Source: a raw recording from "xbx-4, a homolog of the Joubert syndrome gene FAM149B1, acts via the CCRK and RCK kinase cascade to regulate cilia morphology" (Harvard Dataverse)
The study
The authors film GFP-tagged XBX-4, the worm homolog of the Joubert syndrome protein FAM149B1, in sensory cilia of live C. elegans, in wild type and in mutants lacking normal DYF-18 (the worm CCRK kinase). Movies cover amphid and AWA cilia in the head and phasmid cilia in the tail, and were collected for kymographs and particle velocities. All recordings were deposited, including those filed as not moving or discarded, so movement should not be assumed.

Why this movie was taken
It is one of several wild-type phasmid recordings. It shows the tail, imaged at the phasmid cilia. Grey is XBX-4::GFP, expressed from the xbx-4 promoter (promoter and tag order inferred from the file name); dendrites and tissue autofluorescence may also appear. Single plane, one channel, 512 x 512 px, 0.133 µm per pixel; 308 frames about 0.301 s apart, 0 to 92.3 s. No stimulus is recorded; age, immobilisation and orientation are unknown. Display: light smoothing, fixed contrast, gamma 0.5 (brightest spots may clip), no bleach correction. The stack was probably motion-aligned, so shifting black edges and whole-image jumps or rotations may be artefacts.

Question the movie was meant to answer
How is XBX-4::GFP distributed in wild-type phasmid cilia, and does any of the signal move along them over time?

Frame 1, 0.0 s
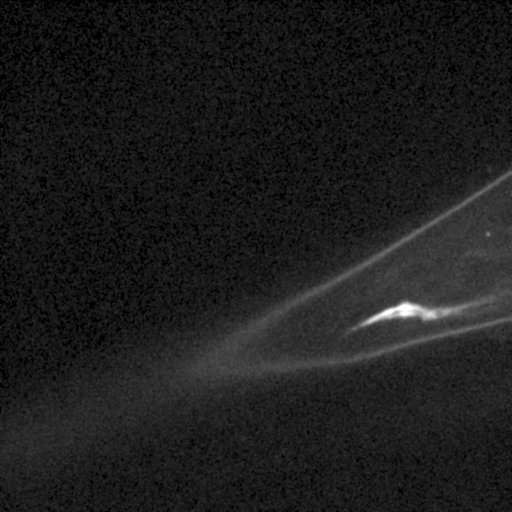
The phasmid is a paired sensory organ in the worm's tail. On each side, the PHA and PHB neurons send dendrites backward from the lumbar ganglion, and each dendrite ends in a cilium inside a glial channel that opens to the outside. In other work on these channel cilia, kinesin-II and OSM-3 carry intraflagellar transport (IFT) trains outward at about 0.7 µm/s along the doublet microtubules and OSM-3 alone runs faster in the distal singlet region, while dynein brings trains back. The recording asks whether XBX-4, probably a partner of the DYF-18/CCRK kinase pathway that tunes ciliary structure and length, rides such trains or stays put.

At the start, XBX-4::GFP is strongly concentrated in the ciliary region, which tapers toward the tail tip, and is much weaker in the dendrites running back toward the body. At least two strands overlap, consistent with PHA and PHB lying side by side. The signal is strongest about 8 µm from the fading tip, roughly one cilium length, so this may be a ciliary base; a second swelling nearer the dendrite could be the other neuron's base or a dendritic ending. Clipping may hide differences there. The tail outline is probably cuticle autofluorescence. One frame cannot reveal transport.

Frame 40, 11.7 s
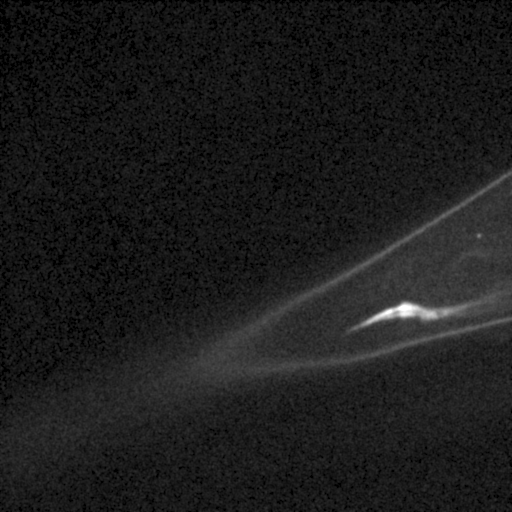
XBX-4 is moving outward along the phasmid cilia. Between the probable base and the thin distal end, faint brighter bands travel steadily tipward at about 0.9 µm/s, while no such stream appears in the dendrites or the cuticle. One band leaves the probable base near 8 s and has covered about 3 µm by 11.7 s. In other work, IFT components in C. elegans cilia move outward at about 0.75 to 0.8 µm/s in the middle segment and 1.2 µm/s in the distal segment (PMC3112216), so XBX-4 is probably riding kinesin-driven trains.

The trains are small ripples on a much larger steady pool, which keeps its shape from the probable base into the tapering shaft. A local maximum in the shaft, about 2.5 µm beyond the brightest point, was already present at the start and stays in place. A fixed accumulation, or a spot where PHA and PHB overlap, explains it better than a passing train.

A separate punctum in the tail tissue shifts up to 1.6 µm tailward, mostly between 4 and 8 s, while the cilia stay in place. It could be a moving granule or tissue sliding relative to the aligned cilia; it is not ciliary transport.

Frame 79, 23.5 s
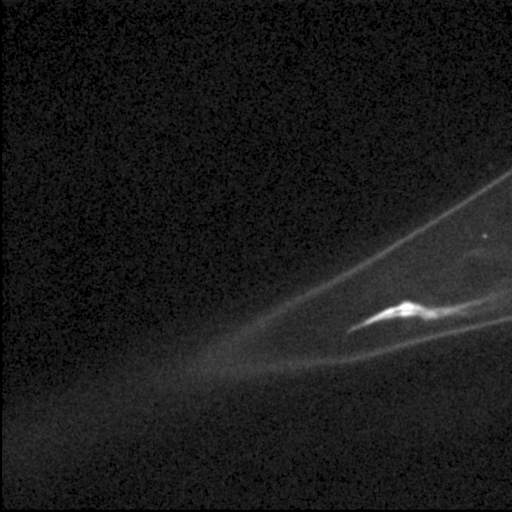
The phasmid cilia go on carrying XBX-4 outward: the tipward stream along the shaft persists, though weaker than before, at about 0.8 to 0.9 µm/s, with no comparable stream coming back. Delivery therefore seems continuous rather than a single burst. The pool it feeds keeps its profile, densest around the probable base and thinning toward the tip, and the cilia hardly dim over this interval, so outward traffic is probably matched by return or loss that is too dim or too scattered to see here.

The shaft patch remains at the same distance from the probable base. Since trains pass through this stretch without shifting it, it is more likely a lingering accumulation or a spot where two cilia overlap than a train.

The tail tissue does move. The separate punctum shifts about 0.6 to 0.7 µm back toward the body, in one step soon after 11.7 s and another after about 21.7 s, and a faint curved structure lies beside it. This reversal favours slight body movement, perhaps muscle activity, over directed granule transport.

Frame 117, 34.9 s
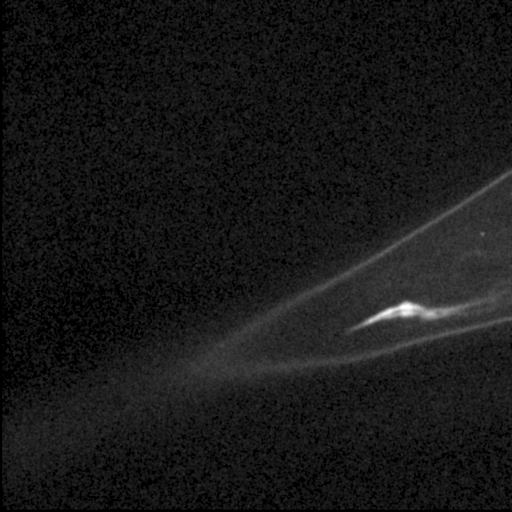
XBX-4 transport along the phasmid cilia is again clear: bands run from the probable base toward the tip at about 0.9 µm/s, more distinctly than in the previous interval, with no return stream resolved. Trains keep loading XBX-4 while the overall profile barely changes, which fits a pool that is exchanged as well as retained.

The probable base and the shaft beyond it dim by roughly 10%, and the tail's autofluorescence dims by a similar amount, so bleaching explains most of it. The swelling nearer the dendrite loses somewhat more, probably because it also drifts out of focus. The patch in the shaft is still a distinct local maximum at the same place, which again fits a fixed accumulation or overlap of two cilia.

The separate tissue punctum first continues bodyward by about 0.4 µm, then swings tailward by about 0.7 µm between 27.5 and 30 s and holds. This back-and-forth fits slight body movement relative to the aligned cilia better than directed transport.

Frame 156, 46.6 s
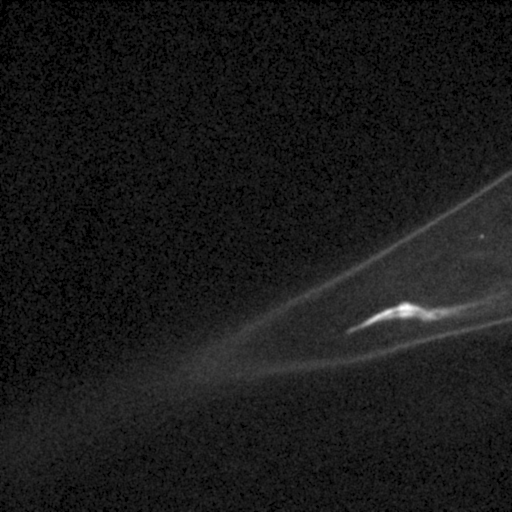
The phasmid cilia send out one of their clearest XBX-4 trains near the end of this interval: a band leaves the probable base at about 43.5 s and is moving tipward at about 0.95 µm/s, faster than the 0.75 to 0.8 µm/s usual for the middle segment in other work (PMC3112216). Earlier in the interval the stream is hard to separate from noise, so train size or spacing probably varies, although small focus changes could also hide weak trains.

The pool stays densest at the probable base, about 8 µm from an unchanged visible tip, with no sign of cilium shortening. The distal end brightens by some 15% while the probable base and the swelling nearer the dendrite dim. A slight tilt through the single focal plane would produce opposite changes at the two ends; fresh XBX-4 reaching the tip is possible too. A faint terminal spot at 46.6 s lies within the moment-to-moment fluctuation there, so it is not good evidence for an accumulation.

The tissue punctum wanders tailward, then bodyward, and ends about 0.3 µm nearer the cilia, consistent with slight body movement rather than transport.

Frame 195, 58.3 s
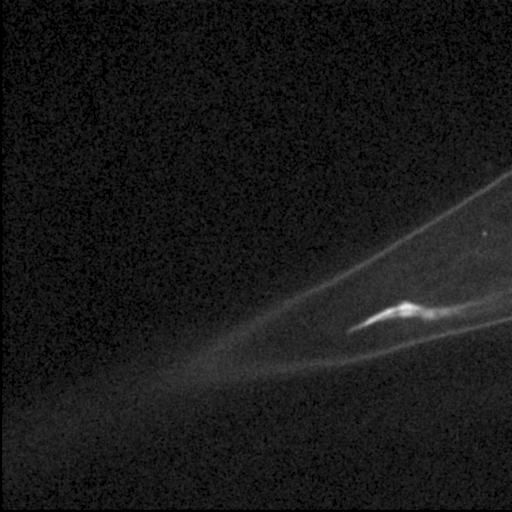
The phasmid cilia complete one clear XBX-4 delivery: the train already under way at 46.6 s continues tipward, nearing the thin distal part of the cilium by about 48.5 s. After that no stream stands out above noise for the rest of the interval. Traffic may thin out here, but weak trains could be missed, because the probable base and shaft dim by about 15% at the same time. That is faster than the tail's autofluorescence fades, so a small focus or tilt change probably adds to bleaching.

The distal end does not share the loss and the visible tip stays where it was. A tilt that favours the tip would do this, as would continued arrival of unbleached XBX-4 by train. The swelling nearer the dendrite and the weaker patch just beyond it keep their places, so they are lasting features of the dendrite endings or overlapping processes rather than material on its way into a cilium.

The tissue punctum jumps about 1.2 µm bodyward between 50.6 and 55.4 s, most steeply around 52 s, then slips about half of that back tailward. This again fits body movement better than directed transport.

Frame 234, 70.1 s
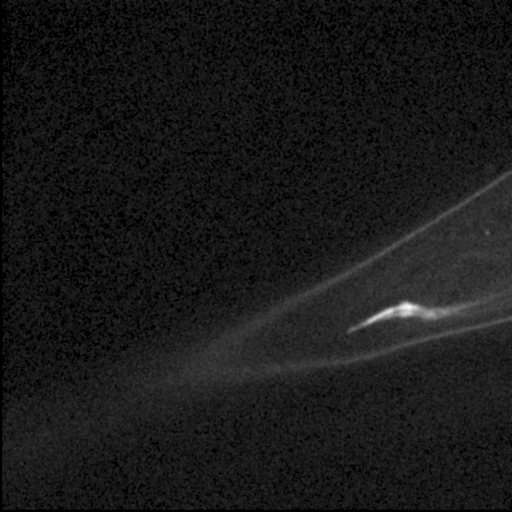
Outward XBX-4 transport is plain again in the phasmid cilia: bands run tipward along the shaft at about 0.9 µm/s, with no return stream of similar strength. Trains therefore still enter after the quieter stretch. The pool holds its level: the probable base, shaft and dendritic swelling scarcely dim over this interval, the profile stays densest at the probable base, and the visible length is unchanged. Steady levels with continuing outward traffic suggest that delivery is balanced by return or exchange, although the return leg itself is not resolved.

The swelling nearer the dendrite keeps the same position and contrast with the shaft, so it is a lasting structure rather than a passing accumulation. A fainter second strand runs alongside the dendrite, consistent with PHA and PHB lying side by side.

The tissue punctum drifts slightly tailward, then steps bodyward mainly between 62 and 65 s, ending about 0.4 µm from where it was while the cilia barely shift. This again fits tissue movement relative to the aligned cilia.

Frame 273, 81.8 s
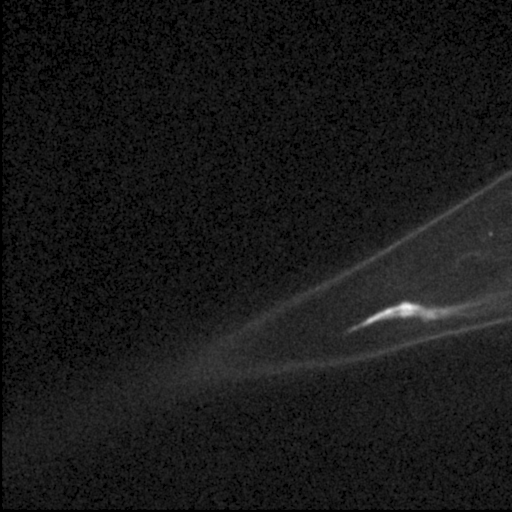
The phasmid cilia send out two well-defined XBX-4 trains, leaving the probable base near 70.4 and 76.8 s and crossing almost 5 µm of shaft in 4.5 to 5 s, at about 1 µm/s. That rate lies between the 0.75 to 0.8 µm/s reported for IFT in the middle segment, where kinesin-II and OSM-3 work together, and the 1.2 µm/s reported in the distal segment, where OSM-3 works alone (PMC3112216). Neither can be followed through the thin last 2 to 3 µm, where the signal is dim and fluctuates.

The pool itself hardly changes: it remains concentrated at the probable base and tapers toward the same tip, with no net redistribution. The shaft patch beyond the base is still in place, so trains pass it without carrying it along. At the probable base, one of the two closely spaced strands is now clearly the weaker, which PHA and PHB shifting their overlap or focus could produce.

The curved tissue structure seen earlier becomes clearer, supporting a small change in focal depth, and the tissue punctum drifts about 0.4 µm, mostly bodyward after 74 s, consistent with slight body movement.

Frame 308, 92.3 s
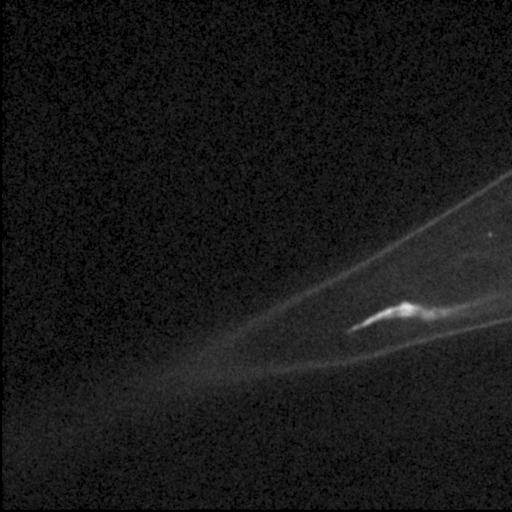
The phasmid cilia end the recording with XBX-4 still moving outward, though the tipward stream is now only just above noise. It runs on top of a pool that has kept its place: densest at the probable base, tapering toward an unchanged tip, so cilium length has not visibly changed in 92 s. The probable base and shaft dim by a further 10% or so while the distal end does not. Autofluorescence is nearly level over this interval, and the curved tissue structure fades, so slight defocus probably explains more of this loss than bleaching.

Over the whole recording the probable base has lost about a third or more of its signal, much like the tail's autofluorescence, yet the distal 2 to 3 µm has lost almost none. Tilt toward the tip could explain that, but so could XBX-4 arriving there on trains as older molecules bleach. The shaft patch remains a fixed local maximum, now less prominent above the shaft beyond it.

The tissue punctum ends within about 0.2 µm of where it started, having wandered back and forth with the tail. No returning stream is resolved, so how XBX-4 leaves the cilium remains open.

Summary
The PHA and PHB neurons extend cilia from their dendrite endings toward the tail opening, and XBX-4 is enriched in these cilia relative to the dendrites. In other work, kinesin-II and OSM-3 drive IFT outward and dynein drives it back, and DYF-18/CCRK acts through the kinase DYF-5 to restrain cilium length, with XBX-4 regulating DYF-18 (PMC9391949).

From 0 to 92.3 s, XBX-4 stays densest at the probable base, about 8 µm from the visible tip, and tapers outward; the tip position does not change. On this steady pool ride small bands that travel from base toward tip at about 0.9 µm/s, clear in most of the recording, hard to see at 35 to 43 s and after 48.5 s until about 58 s, and weak at the end. Single trains can be followed from about 8.0, 43.5, 70.4 and 76.8 s. A shaft patch about 2.5 µm beyond the brightest point stays fixed throughout, and one of two strands at the base fades relative to the other. A tissue punctum wanders by up to 1.6 µm and ends within about 0.2 µm of its start, consistent with slight body movement. Base, shaft and dendrite dim, mainly through bleaching and some focus change, but the distal end hardly dims.

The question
The movie answers both parts. Distribution: XBX-4::GFP lies along the cilia, strongest at the probable base, weaker distally and low in the dendrites. Assigning signal to PHA or PHB, or naming the base with certainty, is not possible without a marker.

Movement: some of the signal moves outward, in trains at about 0.7 µm/s (0.6 to 0.8) in the proximal half of the shaft and about 1.0 µm/s (0.75 to 1.15) in the more distal half. IFT proteins in other work run at 0.75 to 0.8 µm/s in the middle segment and about 1.2 µm/s distally (PMC3112216), so XBX-4 probably travels with IFT trains. The cuticle and dendrites show no such stream, so body movement does not explain it. Most of the signal is not resolved as moving, and its share cannot be measured here. A return stream is not resolved, nor can trains be followed through the thin last 2 to 3 µm; neither is evidence of absence. The companion wild-type recordings vary: one shows slower tipward streaks, at roughly 0.4 µm/s, and another shows none clearly.

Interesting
1. A swelling persists about 3 µm on the dendritic side of the brightest region. It could be the second neuron's ciliary base, a periciliary compartment, or overlapping dendritic endings. I am confident that it persists but unsure of its identity. Transition-zone markers and PHA- or PHB-specific expression would test this.

2. XBX-4 signal drops steeply about 2.5 µm short of the visible tip, throughout the recording, and trains seem to speed up before that point. The drop could mark the start of the distal singlet microtubules, where OSM-3 works alone, or the end of one of the two cilia. Confidence is low to moderate, since a thinner shaft and defocus also reduce signal. Single-neuron labelling with a middle-segment marker and a uniform ciliary membrane marker would help.

3. The probable base, shaft and dendrite lose a third or more of their signal, as autofluorescence does, but the distal end keeps almost all of its signal. The tip may be resupplied with unbleached XBX-4 by IFT, or may simply have tilted into focus. Confidence is low. FRAP of the distal end, with a second ciliary marker to control for focus, would separate these.

